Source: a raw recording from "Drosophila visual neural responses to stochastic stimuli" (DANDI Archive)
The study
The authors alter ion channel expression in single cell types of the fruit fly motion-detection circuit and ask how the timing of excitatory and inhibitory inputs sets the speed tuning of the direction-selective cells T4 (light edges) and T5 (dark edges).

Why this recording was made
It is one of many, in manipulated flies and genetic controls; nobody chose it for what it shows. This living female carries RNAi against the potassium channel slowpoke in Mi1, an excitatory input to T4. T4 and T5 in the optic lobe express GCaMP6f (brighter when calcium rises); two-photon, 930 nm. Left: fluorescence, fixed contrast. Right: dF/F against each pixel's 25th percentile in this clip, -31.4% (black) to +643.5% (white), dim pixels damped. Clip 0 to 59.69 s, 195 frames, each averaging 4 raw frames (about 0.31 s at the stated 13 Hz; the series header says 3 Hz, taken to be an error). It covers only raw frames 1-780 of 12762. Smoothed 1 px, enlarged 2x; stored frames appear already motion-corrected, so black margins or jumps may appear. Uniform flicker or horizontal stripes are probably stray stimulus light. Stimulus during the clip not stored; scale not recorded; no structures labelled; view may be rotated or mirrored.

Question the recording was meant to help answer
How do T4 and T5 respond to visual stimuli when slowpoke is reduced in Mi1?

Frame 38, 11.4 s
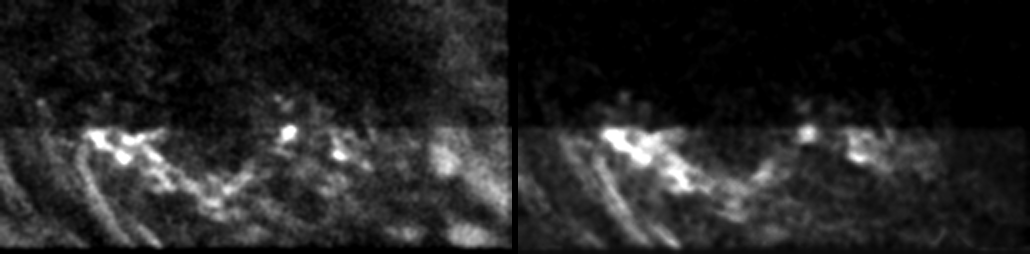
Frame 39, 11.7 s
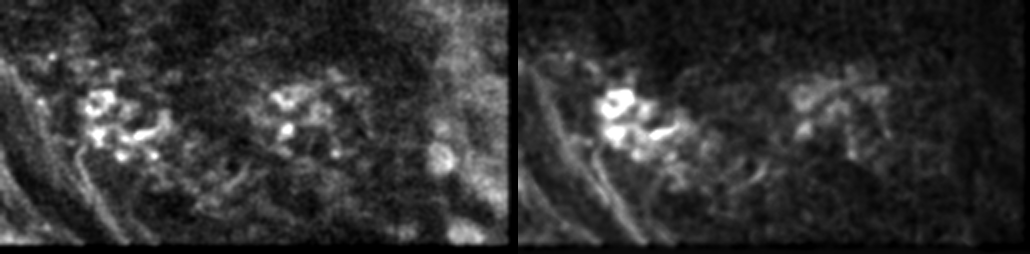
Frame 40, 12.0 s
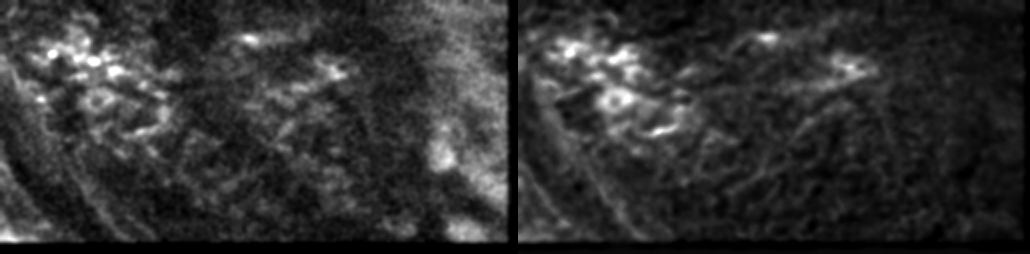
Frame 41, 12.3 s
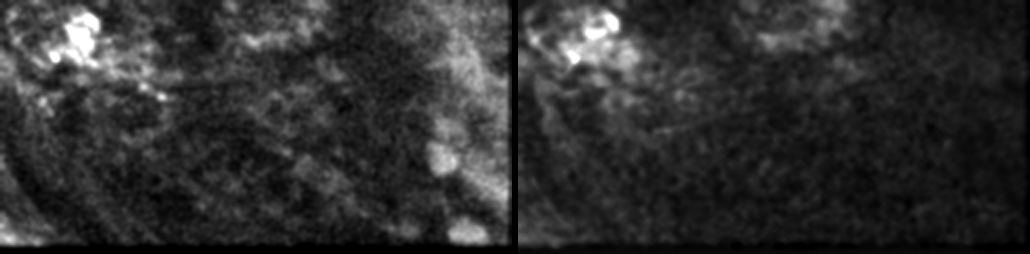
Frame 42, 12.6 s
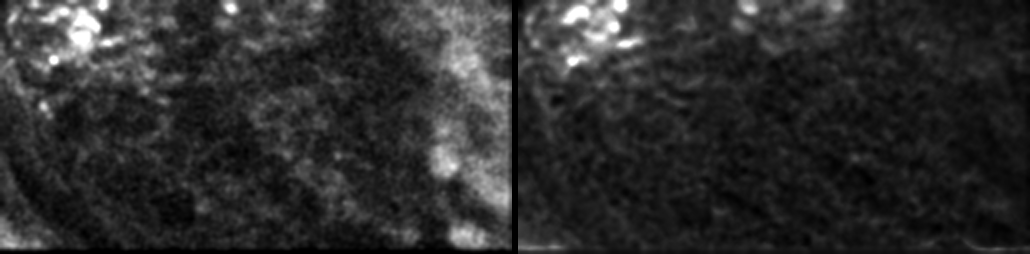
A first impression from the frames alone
The ON/OFF balance differs between strips: one strip strongly favours bright edges, the other answers both more evenly. With bright edges, the strip nearer the gap is much the brighter (11.7, 35.1 s). With dark edges it shows only a few weak beads at 23.7 s and almost nothing at 47.7 s, whereas the strip nearer the clumps is as active or clearly dominant. The bias appears in both directions. From other work, T4 and T5 of matching direction share lobula plate layers, so a strip that is nearly ON-only is not the simple expectation. It could be T4 dendrites in the medulla, uneven labelling, plane geometry, or (speculatively) T4 drive raised by slowpoke loss in Mi1. The notes give a global ON excess; this is a location-dependent one.

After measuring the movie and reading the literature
Light/dark edge balance differs between brain strips
In a fly's motion-sensing brain region, nerve endings on one side of the picture favour moving bright edges more than those on the other side do, and the same lean was seen in two more flies of this genotype and, for one motion direction, in a fly with no gene knocked down.

What could not be tested comes first: the excerpt has one trial per edge polarity and direction, no stored stimulus, and no layer labels, and the source paper's full text could not be read.

T4 cells report moving light edges and T5 cells moving dark edges; their terminals share the four direction-specific layers of the lobula plate. The simple expectation is a similar balance in each layer. The first reader saw a strip that strongly favours bright edges beside one that does not.

The difference is there. Edge polarity is inferred from stray stimulus light. In the main fly the left side gave ON:OFF 7.7 and 9.4 in the two directions, the right side 3.5 and 0.69. The order survives moving the divider, another light correction, dropping saturated pixels and using means instead of maxima. The outright reversal in the second direction depends mostly on one burst at the lower right; higher up the right side is near 1.4-1.5.

The description needs correcting. There are four strips, ordered a, b, b, a by direction, so the bias separates a left pair from a right pair, and the left pair is not ON-only. The best reading is four lobula plate layers crossed by an oblique edge; diagonal motion is known to recruit two cardinal regions together (PMC5047565). This identification is inference.

Repeats: both other Mi1-slowpoke flies lean the same way, though one shows no clear difference in direction a. A driver-only control, re-registered for motion, also leans the same way: 3.45 against 0.85 in direction b, no clear difference in a. In total 4 of 4 measurable flies agree; intervals exclude equality in 4 of 4 for b but only 2 of 4 for a. Two further flies could not be scored. Because the effect appears without slowpoke RNAi, the reader's speculation about Mi1 loses its footing as sole cause; amplification is untested.

Cause is untested. Labelling, imaging depth and how this stimulus drives each cell class are the likeliest explanations. In wild-type flies T4 and T5 unit counts already differ by layer pair (about 0.46 in A+B, 1.13 in C+D, from PMC8769539), making this a known kind of variation. What remains new is a difference in response size within one field, seen in four flies; if the ON-rich pair is layers 1/2, its sign opposes those counts.

Averaging and smoothing act equally on both sides and polarities and could not create the contrast; the short excerpt leaves chance open. The decisive test is to score the remaining roughly 12,000 raw frames per fly, with stimulus logs, per layer in stable controls.

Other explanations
1) A consistent wild-type difference in T4 versus T5 calcium signal between layer pairs, about 20%. For: 4 of 4 flies including an unmanipulated one. Against: direction a shows it clearly in only 2 of 4; published counts have the opposite sign if the ON-rich pair is layers 1/2.
2) Slowpoke loss in Mi1 raises T4 in one pair, about 5%. Against: present without slowpoke RNAi, and Mi1 supplies all T4 subtypes. For: gap-side ON:OFF is largest in main and 501 (3.8-9.4 vs 2.75-3.45 in the control), but 099 (3.05-3.5) equals the control. A modest amplification is untested.
3) Left strips are T4 dendrites in the medulla, about 5%. Against: they answer OFF (099 left OFF 0.05-0.06) and separate by direction.
4) Chance of single trials or an OFF wave missing part of a strip, about 10%. Trials cannot be repeated inside the excerpt.
5) Processing artefact, under 5%: saturation, stray light, divider, max statistic and placebo windows tested. Averaging 4 frames and smoothing treat both edges and both sides alike; the dF/F display is not used. The short excerpt can only produce the finding through chance (rival 4).

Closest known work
PMC8769539 (Henning et al. 2022; opened, passages), the nearest: GCaMP6f in wild-type T4/T5 terminals, ON and OFF edges, units by layer. T4/T5 units: A 479/926, B 252/662, C 365/220, D 280/353, i.e. about 0.46 for A+B and 1.13 for C+D (my arithmetic). Same: T4:T5 balance differs between layer pairs; dorsal planes hardly show C/D. Differs: counts, not amplitudes; not discussed as an ON:OFF layer effect in the passages read; sign opposite to ours if our ON-rich pair is layers 1/2, same if it is 3/4. Left as new: only the response-amplitude difference within single fields, with uncertain layer names.
PMC5047565 (Yue et al. 2016; opened, passages): diagonal motion activates regions of two cardinal directions; same as strips lighting in pairs; ON:OFF balance not seen.
PMC5582866 (Haag et al. 2017; abstract only): all T4 and T5 subtypes share the same mechanisms.
PMC6338461 (Shinomiya et al. 2019; abstract only): T4 and T5 input connectome.

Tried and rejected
Rejected: two-strip description; an ON-only strip; saturation, stray light, divider, max statistic; T4-dendrite reading; slowpoke loss as sole cause. A first whole-frame registration of the moving controls failed; masked registration rescued rec_15982449 (frame correlation mostly 0.7-0.9, as low as 0.47-0.52 in single event frames) but not rec_15982527. Ten literature searches found no layer-dependent ON:OFF amplitude report.

